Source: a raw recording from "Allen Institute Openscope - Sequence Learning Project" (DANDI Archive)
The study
Head-fixed mice passively watch three 2 s greyscale natural movie clips (A, B, C) before, during and after training on the fixed order A-B-C, while two-photon imaging covers four visual cortical areas. It asks whether neurons come to predict a learned sequence, and whether this is common to several areas.

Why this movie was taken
It is one of many recordings, not chosen for what it shows. Awake female mouse 677038 (106 days; Cux2-CreERT2;Camk2a-tTA;Ai93, GCaMP6f in upper-layer excitatory neurons) had 2 earlier training sessions on record. Field: anteromedial visual cortex (AM), 259 µm deep, about 1 min into a random-order session. Left: fluorescence, fixed contrast. Right: dF/F against each pixel's clip median, 0% black to +26% white; flickering speckle is noise. 142 frames, 0-59.25 s, about 0.42 s apart, each averaging 4 raw frames; 1.2 µm pixels; motion-corrected by the authors, smoothed, no bleaching correction. Running speed 0 throughout. Stimulus onsets (s): grey -1.2, A 0.8, B 2.8, C 4.8, C 6.8, B 8.8, grey 10.8, 12.8, 14.8, C 16.8, A 18.8, A 20.8, grey 22.8, B 24.8, grey 26.8, B 28.8, A 30.8, B 32.8, 34.8, 36.8, C 38.8, grey 40.8, A 42.8, C 44.8, A 46.8, B 48.8, C 50.8, B 52.8, grey 54.8, C 56.8, B 58.8.

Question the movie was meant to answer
Which cells, if any, change brightness, when, and is there any relation to the clips or grey screen?

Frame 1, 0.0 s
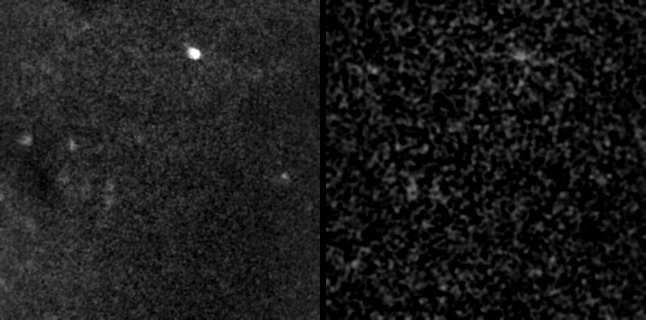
The system is a sheet of upper-layer excitatory neurons in the anteromedial visual cortex (AM) of an awake, stationary mouse. AM lies beyond primary visual cortex and receives input from it and other visual areas, along with feedback and arousal signals. When one of these neurons spikes, calcium enters through voltage-gated channels and binds GCaMP6f, which brightens within roughly a hundred milliseconds and fades over several hundred more. Brief bursts should therefore appear in one or a few frames, while isolated spikes may be lost in the noise. The experiment asks whether cells respond to particular clips and whether learning A-B-C makes them predict what follows; this random order removes any reliable sequence.

The screen has been grey for 1.2 s, and clip A begins at 0.8 s. The population looks mostly quiet: one cell is intensely fluorescent, a few others are faintly visible, and most neurons merge into the dim neuropil. A dark patch beside the faint cells is probably a blood vessel's shadow. The bright cell's steady fluorescence may reflect high indicator content or chronically raised calcium, so brightness alone does not show spiking. Its dF/F is slightly above its own median, a weak hint of activity that one frame cannot confirm.

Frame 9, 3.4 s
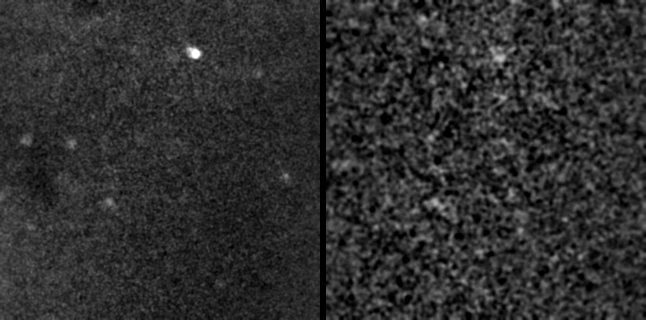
The intensely fluorescent cell fires a brief burst while the screen is still grey. Its dF/F flares at 0.4 s, when the soma is more than a third brighter than its later level; about half of that rise is gone by 0.8 s, but a third remains at 1.3 s and it reaches baseline only near 2.5 s. A rise and slow fall like this fits calcium entering during several spikes and then being cleared. Faint streaks around the soma brighten too, probably its dendrites or nearby neuropil, and these are gone by 0.8 s. The burst begins before clip A at 0.8 s, so A cannot have triggered it. With no predictable order here, spontaneous firing is the simplest explanation. The cell is therefore electrically active despite its high resting brightness.

During clip A the whole field sits below its median and no cell responds clearly. At 3.4 s, about 0.6 s into clip B, dF/F rises across the field, with small local peaks beside the bright cell and at a faint soma below the vessel shadow. Synchronous neuropil input could do this, but a slight focal shift or screen light could too; one frame cannot decide.

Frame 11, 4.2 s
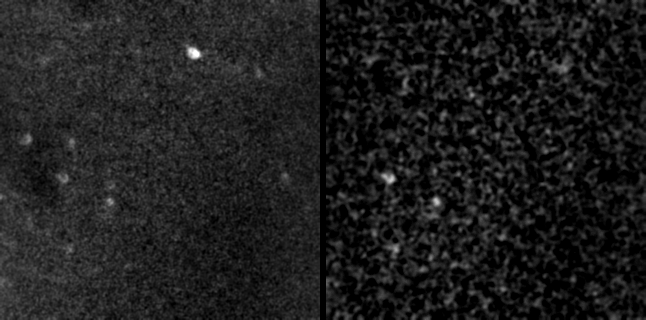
Three small spots near and below the vessel shadow brighten together about 1.4 s into clip B, while the shared signal across the field keeps falling. The clearest is a ring-shaped soma at the shadow's edge, barely visible at 3.8 s. Its dark centre fits GCaMP6f being excluded from the nucleus. The faint soma mentioned earlier is the second; it had largely faded at 3.8 s, so its 3.4 s peak was probably separate. The third is weaker, lower down.

Spiking is a plausible cause: a few cells responding to a feature late in the clip would produce sparse rises against quiet neighbours. However, other faint somata change shape and the one far across the field dims, so a slight focal shift could instead be bringing these cells into the plane. Recurrence at the same point in the next B, from 8.8 s, would favour a visual response.

The field-wide rise at 3.4 s declines stepwise: nearly two thirds is left at 3.8 s and about a third at 4.2 s, so the field is still somewhat above its median. The intensely fluorescent cell shows no new burst.

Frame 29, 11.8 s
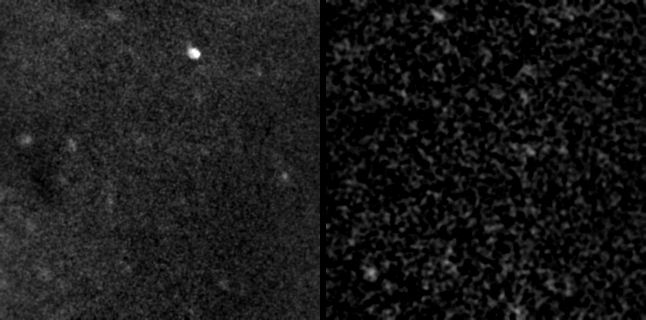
Different neurons fire brief, sparse bursts. The strongest comes from a soma beside the intensely fluorescent cell, previously lost in the neuropil: it flares at 6.7 s, about 1.9 s into clip C, while its neighbours stay put, keeps a third of its signal at 7.1 s and is gone by 8.0 s. Such an isolated rise fits calcium entry during spiking better than a focal shift. A small mid-field spot then stands out for one frame at 8.4 s, late in the next C.

During the second B, a soma near the upper edge is already up at 9.7 s, 0.9 s in, peaks at 10.1 s and has largely faded by 11.8 s. A soma near the lower edge blips at 9.7 s, then fires a longer bout from 10.9 s that is still raised at 11.8 s. A neighbour of it flares hardest of all in this stretch at 10.9 s, as grey begins, and is back near baseline by 11.8 s; such timing fits spiking late in B or spontaneous firing.

The three spots from the first B faded by 5.5 s and are not raised at 10.1 or 10.5 s, which weakens a reliable B response. The field-wide level swings almost uniformly, higher at 5.5 and 9.2 s and lower at 6.7, 8.0 and 10.5 s, so screen light is a likelier cause than shared neuropil input.

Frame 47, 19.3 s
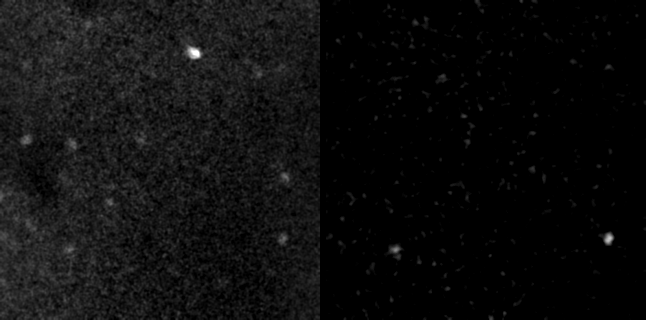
The network keeps firing sparsely, with different neurons taking turns in grey and during clips. At 12.2 s, in grey, the lower-edge soma flares again and a spot at or next to the earlier upper-edge soma joins it, with weaker spots low in the field; these have faded by 13.0 s. A far lateral soma then rises twice in grey, at 13.4 and 15.1 s. At 15.5 s a soma at the vessel shadow's edge brightens and is down again by 16.8 s. With the screen unchanging, all of this is probably spontaneous.

A central soma rises from 17.6 s, 0.9 s into C, and is brightest at 18.9 s, just after A replaces C, before fading at 19.3 s. A lower-field soma, at the site of the third spot from the opening B, flares at 18.5 s, late in C, and is fading at 19.3 s. The far lateral soma is also up at 18.5 s and strongest at 19.3 s. Spiking fits these confined rises. Because they all began during C, A did not start them, and the lateral cell's earlier rises in grey argue against a dedicated clip response.

Field-wide signal climbs from 13.0 to 15.5 s under unchanging grey, so my screen-light explanation cannot cover this rise. Shared neuropil activity, perhaps set by arousal, or slight focal drift is likelier. The later fall coincides with C.

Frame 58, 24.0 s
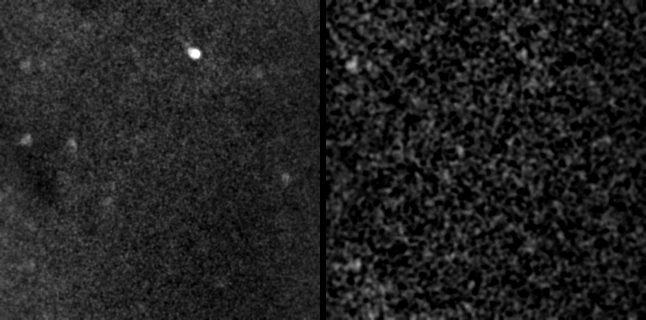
The network stays sparse through two consecutive A clips, and neither repeats a response seen in the other. The far lateral soma is near baseline by 19.8 s, a fall that fits calcium clearing after a short burst. It is not raised at 21.0-21.9 s, either side of the matching moment in the second A, so its 19.3 s peak was not a reliable A response, in keeping with a bout that had begun before the first A.

A ring-shaped soma in the upper field brightens at 20.2 s, 1.4 s into A, while its surroundings are dark; it stays silent at 22.3 s, the same phase of the repeat. An elongated soma or process near the lower edge rises at 21.9 s and fades by 22.3 s. In grey at 24.0 s, one upper and one lower soma rise modestly, probably spontaneously.

The field-wide signal is lowest late in both As and climbs in grey. That repeated low partly revives screen light as an explanation, though clip-locked neuropil activity remains possible.

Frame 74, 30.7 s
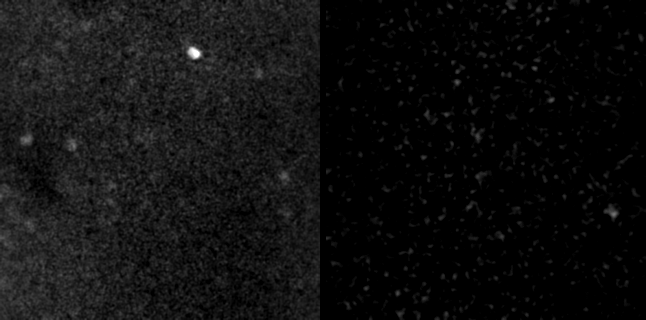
Individual AM neurons still fire sparsely, and two B clips separated by grey recruit no common set of cells. The upper soma that rose in grey peaks at 24.4 s and is clearing as B begins. Early in that B, at 25.2 s, a small spot near the lower lateral corner brightens, then is gone by 26.1 s. That later frame nearly matches the phase at which three spots near the vessel shadow rose in the opening B, yet none is raised, further weakening a reliable B response.

A soma lateral to the intensely fluorescent cell fires at 27.7 s, 0.9 s into grey, and again at 29.4 s, 0.6 s into the second B, nearly clearing by 29.8 s. Its grey burst, and its silence at 25.2 s in the previous B, make spontaneous firing at least as likely as a B response. The strongest rise comes from a small, compact soma or process in the upper field, bright for a single frame at 30.3 s, 1.5 s into B. At 30.7 s a different lateral soma stands out while its surroundings are very low. Brief spiking probably explains these confined rises.

What does recur is a field-wide rise 0.4-0.6 s into all four Bs so far. Clip-locked neuropil input or screen light could cause it. Yet the level under identical grey is lower at 27.3 s than at 24.0 s, so screen light alone is insufficient.

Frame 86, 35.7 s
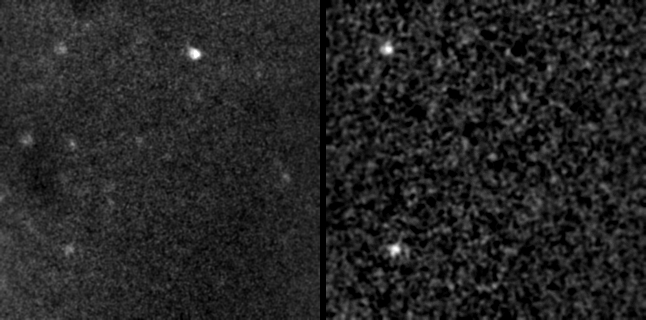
Individual neurons again take turns, though one now bursts repeatedly. The soma lateral to the intensely fluorescent cell that rose at 27.7 and 29.4 s flares at 31.5 s, 0.7 s into A, nearly clears by 32.4 s, then flares again at 32.8 s, as A gives way to B, and is fading at 33.2 s, 0.4 s into B. Repeated calcium rises separated by clearance fit separate bouts of spiking. Having fired in grey, in A and around the switch to B, it is unlikely to be selective for B; it may respond to features common to the clips or fire on its own.

A lower-field soma begins to rise at 34.5 s, late in the first of two consecutive Bs, is higher at 34.9 s, 0.1 s into the repeat, and stays raised to 35.7 s, when an upper-field soma joins it. Its bout therefore started before the repeat. The far lateral soma is modestly raised from 34.0 to 34.9 s and then falls silent, so neighbours with overlapping bouts still end them independently.

Field-wide signal again falls late in A and rises within B, strengthening a link to the clips without separating screen light from neuropil input.

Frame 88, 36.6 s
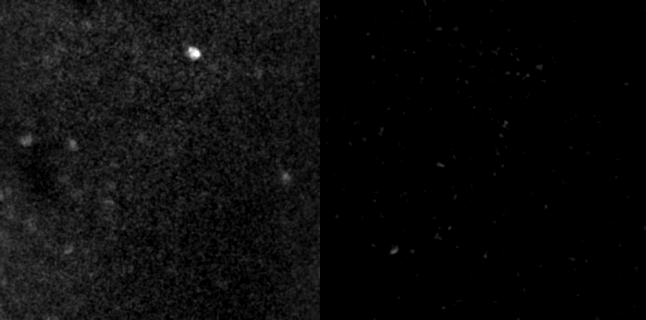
The lower-field neuron prolongs its bout through the second consecutive B, reaching its strongest signal at 36.1 s, while the upper-field soma fades slightly. The far lateral soma fires again then, 1.3 s into B. Spiking probably drives these confined rises. By 36.6 s the upper and lateral somata no longer stand out even in the raw fluorescence, and only a remnant of the lower one remains, so calcium is probably being cleared.

At the same time, dF/F drops below baseline almost everywhere in a single frame, 1.8 s into B. The intensely fluorescent cell and the somata near the vessel shadow stay distinct, so this looks more like loss of a shared background than widespread neuronal silencing. The vessel shadow, which holds no indicator, darkens almost as much as the tissue, and similar lows late in B at 10.5 and 30.7 s favour clip-dependent screen light, though a coordinated neuropil decrease remains possible. The constantly visible somata keep their contrast, so a focal shift is unlikely to explain the fading. The third consecutive B begins at 36.8 s and offers another test of recurrence.

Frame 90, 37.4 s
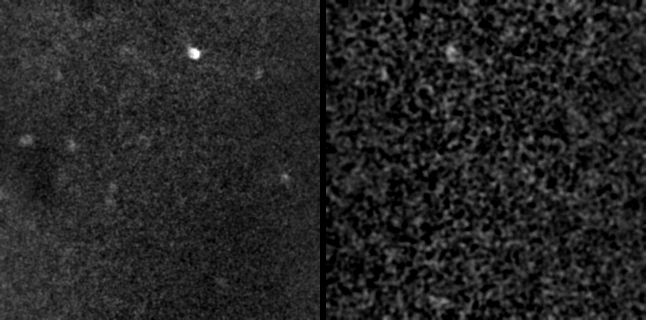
The lower-field neuron's bout ends and its calcium clears: the remnant is gone by 37.0 s, 0.2 s into the third consecutive B, and does not return when the surrounding signal recovers at 37.4 s. It therefore did not fire throughout B, which fits a spontaneous bout at least as well as a clip response.

Field-wide signal stays low at 37.0 s, then jumps almost uniformly at 37.4 s, 0.6 s into B, much as in earlier Bs. Because the clip repeats without a grey gap, its own content probably sets this timing. The rapid, even change suits screen light, although clip-locked neuropil input is not excluded.

Above this raised background, a faint soma level with the intensely fluorescent cell brightens modestly, with weaker spots below it and near the lower edge. Sparse spiking is plausible. This soma lies on the vessel side of the intensely fluorescent cell, so it is not the lateral cell raised at 29.4 s. It was also weakly up at 35.3 s, 0.5 s into the preceding B, but not at that phase of the other earlier Bs, so two weak rises do not establish a response.

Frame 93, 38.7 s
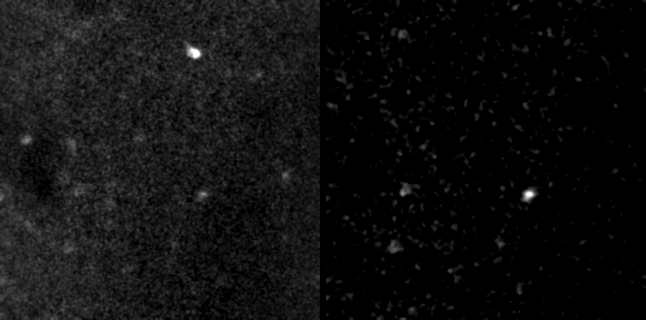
A single neuron in the central field fires what is probably a sharp burst late in the third consecutive B: its soma, indistinct at 38.2 s, flares at 38.7 s, 1.9 s into the clip, in raw fluorescence as well as dF/F. Its abrupt, confined rise against a falling background fits spike-driven calcium entry, and it comes just before C begins at 38.8 s, so C did not trigger it. No such flare stood out at 36.6 s, nearly the same phase of the preceding B, so this is not yet a reliable B response.

A lower-field soma brightens more modestly from 37.8 s and stays raised, while an upper one rises at 38.2 s and is fading. The candidate at 37.4 s has gone, so it was brief at most.

Field-wide signal eases, then drops in one frame, much as at 36.6 s. This repeat strengthens the clip link; screen light remains likelier than synchronous neuropil silencing, though a small focal shift could contribute.

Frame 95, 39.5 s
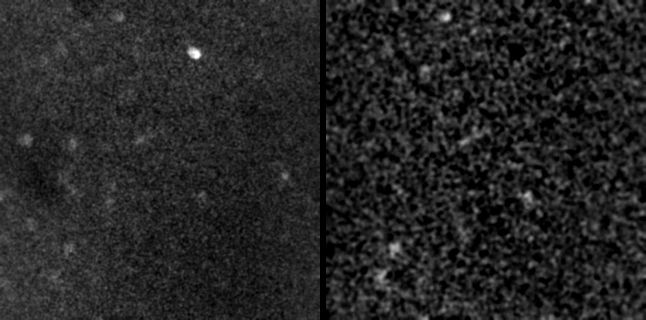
The central neuron's burst carries across the switch from B to C, then ends. Its soma is still strongly raised at 39.1 s, 0.3 s into C, but leaves only a weak remnant at 39.5 s. It may have kept spiking around the switch, though slow calcium clearance could also account for one more bright frame. Its onset came before C, so C at most prolonged the burst.

At 39.5 s, 0.7 s into C, a soma near the upper edge brightens in raw fluorescence too, and an oblique soma or process appears in the mid-field. Two lower-field spots also stand out; one was raised at 38.7 s but not distinct at 39.1 s. Sparse spiking is plausible, but such quick reappearance, with changing outlines elsewhere, allows a slight focal shift.

Field-wide signal recovers in two steps, and was also high 0.7 s into the first C. The intensely fluorescent cell stays dark in dF/F, as expected if the rise is added background, such as screen light or neuropil, diluted by its high baseline.

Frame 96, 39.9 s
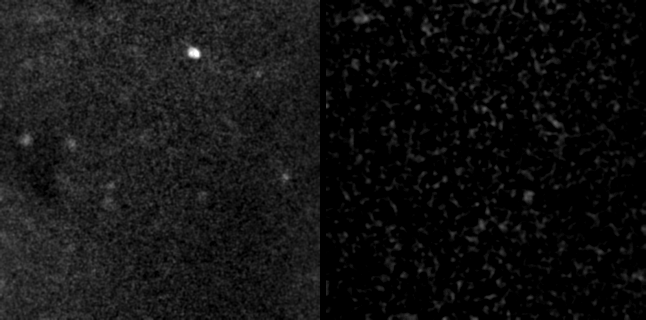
The population's short-lived calcium rises end together 1.1 s into C, while the shared background collapses in one frame. The upper-edge soma, the oblique soma or process and both lower-field spots lose their dF/F peaks, and the upper-edge soma and the lower-field soma also fade in raw fluorescence. A few spikes followed by calcium clearance could explain this, and two of these sites, the upper-edge and lower-field somata, had already fired on separate occasions. A brief focal shift would also make unrelated structures come and go together, but the constantly visible somata keep their contrast in both frames, so it is the weaker explanation. Single-frame rises remain weak candidates for C responses.

One central soma, probably the neuron that flared at 38.7 s, still stands slightly above its surroundings. Its calcium is therefore clearing more slowly than I implied, or it fired a few more spikes.

The intensely fluorescent cell and the somata by the vessel shadow stay distinct, so this is not general silencing. The field was also low at 8.0 and 18.1 s, 1.2-1.3 s into earlier Cs, which again favours clip-locked screen light, with coordinated neuropil still possible.

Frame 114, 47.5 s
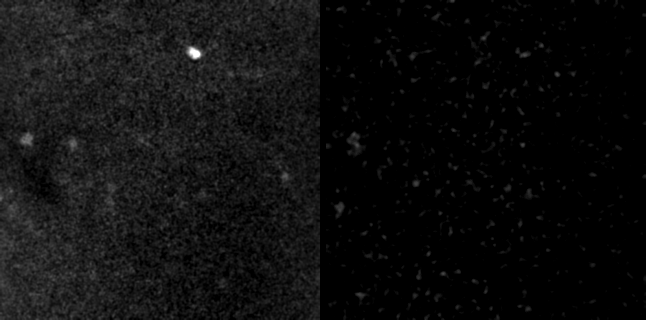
Several neurons brighten together late in C: at 40.3 s, 1.5 s in, the central soma that fired at 17.6-18.9 s, the soma lateral to the intensely fluorescent cell, a soma at the vessel shadow's edge and some weaker upper-field spots stand out above a dark field, and all have faded by 41.2 s, in grey. These cells had fired apart before, so a brief, loose co-activation is plausible, though one frame leaves some room for a focal shift.

The long-visible soma beside the vessel shadow flares sharply at 44.5 s, 1.7 s into A, and has cleared by 45.0 s, which fits a short burst; only weak rises follow at 45.8-46.2 s in C and, with a patch nearer the lateral edge, at 47.5 s in the next A. At 45.0 s, 0.2 s into C, dF/F flares at or just beside the intensely fluorescent cell and has gone by 46.2 s. A small burst is plausible, though a tiny shift of so bright a cell could mimic it.

Field-wide signal rises in grey, dips in A, recovers by 45.0 s, and is low at 46.2 s, extending the late-C pattern. Slight unevenness across the field at that low is no larger than the ordinary variation between frames, so it does not count against uniform screen light.

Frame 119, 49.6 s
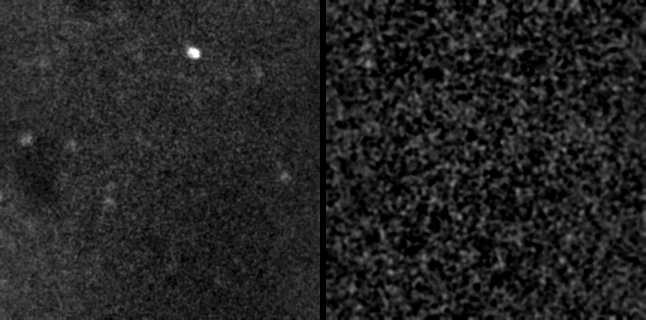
The two candidates from early in this A fall silent quickly: the soma at the vessel shadow's edge and the more lateral patch lose their weak dF/F peaks by 47.9 s, although the surrounding signal is slightly higher then. Calcium clearing after a short bout fits, but their shared, one-frame loss also allows noise or a small focal shift. The vessel-edge soma's sharp flare late in the preceding A, at 44.5 s, has no clear counterpart at 48.3-48.7 s, so it was not a reliable response to A. A small elongated soma or process in the lower field stands out at 47.9 s, 1.1 s into A, and is gone by 48.3 s, so it is at most a brief burst.

No neuron responds clearly to B. By 49.6 s, 0.8 s in, one faint upper-field soma rises just above its surroundings, too weakly to call, and the intensely fluorescent cell does not burst.

The field-wide signal bottoms out late in A, recovers slightly at 48.7 s, then climbs strongly at 49.2 and 49.6 s. Both phases match earlier As and Bs, so the clips probably set them. Their speed and near-uniformity suit screen light, without excluding a smaller neuropil contribution.

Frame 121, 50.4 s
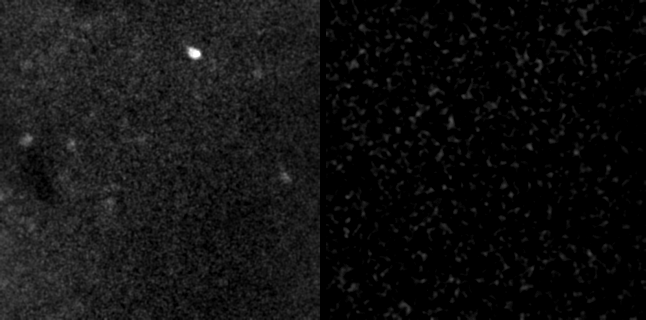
No neuron gives a clear response in the middle or late part of this B; the main change is an abrupt loss of shared background. The faint upper-field candidate at 49.6 s is gone by 50.0 s, so it was probably noise or at most a very brief rise. The three spots near the vessel shadow from the opening B are not raised at 50.0 or 50.4 s, which bracket their earlier phase, adding to the case against a reliable B response there.

The field-wide signal eases at 50.0 s, then collapses at 50.4 s, 1.6 s into B, as it did late in several earlier Bs. The established somata stay visible while the vessel shadow itself darkens by at least as much as the tissue around it. Because a vessel holds no GCaMP6f, that favours lost screen light over neuronal silencing, though out-of-focus neuropil also contributes signal there. The fall is nearly even across the field, as added light would be, so a small neuropil contribution is possible but not needed here.

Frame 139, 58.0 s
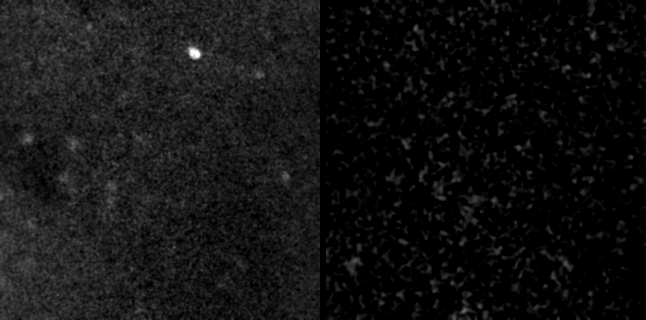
Firing stays sparse. The clearest rises come early in C, at 51.3 s, 0.5 s in: a soma below the vessel shadow and a structure touching the intensely fluorescent cell, perhaps a neighbour or one of its processes, brighten together and are gone by 51.7 s. Brief spiking fits, but neither repeats at this phase of other Cs. A lower-field neuron then bursts around the switch from C to B: its soma, indistinct at 51.7 s, stands out in both raw fluorescence and dF/F at 52.9 s against an otherwise dark field, and is gone by 54.2 s. Spike-driven calcium entry fits, and at only 0.1 s into B it probably began late in C.

At 54.2 s, 1.4 s into B, a soma at the vessel shadow's edge and a spot below rise weakly, perhaps two of the three raised at this phase of the opening B. The shadow-edge soma was already a little brighter at 52.5 s, late in C, so its rise is not tied to B, and failures in other Bs make a B response there unreliable at best.

In grey, a weak patch lateral to the intensely fluorescent cell appears at 56.7 s, before C. At 58.0 s, 1.2 s into C, the shared background falls as in earlier Cs, while two lower-field patches remain modestly raised.

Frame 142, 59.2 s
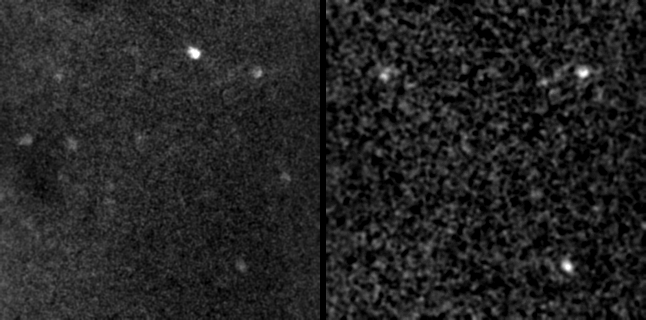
Three separated neurons brighten as C gives way to B. The lower-field one is the cleanest candidate for a B response: its soma is undetectable at 58.8 s, then stands out in both raw fluorescence and dF/F at 59.2 s, 0.4 s into B. It did not fire early in any of the earlier Bs, so this single burst could equally be chance. The upper-field soma and the one lateral to the intensely fluorescent cell are already faintly raised at 58.8 s, as B begins, so B may have strengthened their firing but probably did not start it.

The lateral soma is the cell that rose 0.6 s into the B at 28.8 s and burst as the B at 32.8 s began, yet it also fired in grey (27.7 s), in A (31.5 s) and in C (40.3 s) and failed in most Bs, so any B preference is weak. Spike-driven calcium entry is likely, although a faint ring and streak appearing beside it allow some focal shift.

Field-wide signal collapses late in C and jumps early in B, as before. Over the minute, this shared signal follows the clips far more reliably than any neuron, whose bursts stay sparse and irregular.

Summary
Upper-layer excitatory neurons in AM receive visual, feedback and arousal-related input. Their spikes admit calcium, which GCaMP6f reports as brightening that outlasts the spikes. Over this minute the stationary mouse's neurons fired sparsely and mostly took turns. The intensely fluorescent cell brightened at 0.4 s, in grey, and a neighbour flared at 6.7 s. A far lateral soma rose at 13.4 and 15.1 s in grey, at 18.5 s late in C, and most strongly at 19.3 s. The soma lateral to the intensely fluorescent cell rose at 27.7, 29.4, 31.5, 32.8 and 40.3 s. A lower-field neuron stayed raised from 34.5 to 36.1 s, and a central one flared at 38.7-39.1 s across a B-to-C switch. Several somata were up together at 40.3 s, and three separated ones at 59.2 s, two of them already faintly raised at 58.8 s. Most rises faded within about a second, as expected for a few spikes followed by calcium clearance. Meanwhile a shared, field-wide signal rose early in B and fell late in all three clips. Screen light is probably its main source: it changed by nearly the same amount everywhere, the vessel shadow included. A smaller neuropil or focal component may be added.

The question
The movie answers this partly. Individual cells clearly change brightness (6.7, 19.3, 38.7 and 59.2 s), but none shows a reliable relation to a clip or to grey. Among 23 traced sites, no more showed a clip relation than chance would give, though most fired only once or a few times, so weak tuning could be missed. The 19.3 s rise began before A and did not recur in the next A. The soma lateral to the intensely fluorescent cell rose early in a few Bs but failed in most, and also fired in grey, A and C. The shared signal does follow the clips (high at 37.4 and 59.2 s, low at 19.3, 36.6 and 47.5 s): the clip and the moment within it account for about 90% of its variation during clips. It cannot be called neuronal. Random order and few repeats leave sequence prediction untested.

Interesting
1. The shared signal follows clip phase, yet it also drifts in unchanging grey (13.0-15.5 s). Much the same time course for A, B and C appears in this mouse's other AM sessions and in another mouse's posteromedial area, as light from the clips themselves would produce. I am confident of the pattern and fairly confident of light leak, but visually driven neuropil can also be more reliable than somata (in V1, PMC5519560), and the grey drift needs another cause, perhaps arousal-linked neuropil or focal drift. Recording with the laser off, and comparing with pupil size, would separate them.

2. The lower-field neuron active at 34.5-36.1 s was also raised weakly late in the opening B, at 18.5 s in C, and weakly again at 37.8-38.7 s and 39.5 s, so four of nine complete Bs contain a rise. Weak, unreliable tuning or a clustered spontaneous bout could produce this; my confidence is low, because this is no better than chance and three of those Bs are consecutive. Averaging all B trials of the session against shuffled onsets, after neuropil subtraction, would test it.

3. The intensely fluorescent cell stays bright throughout but rarely bursts. High indicator expression or chronically raised calcium, perhaps from poor health, could explain it; in other work, neurons whose nuclei fill with GCaMP respond abnormally (PMC9699699), but this cell is too bright here to judge its nucleus. The brightness is certain, the cause is not. Imaging it across days, with a calcium-independent marker or lifetime measurement, would help.

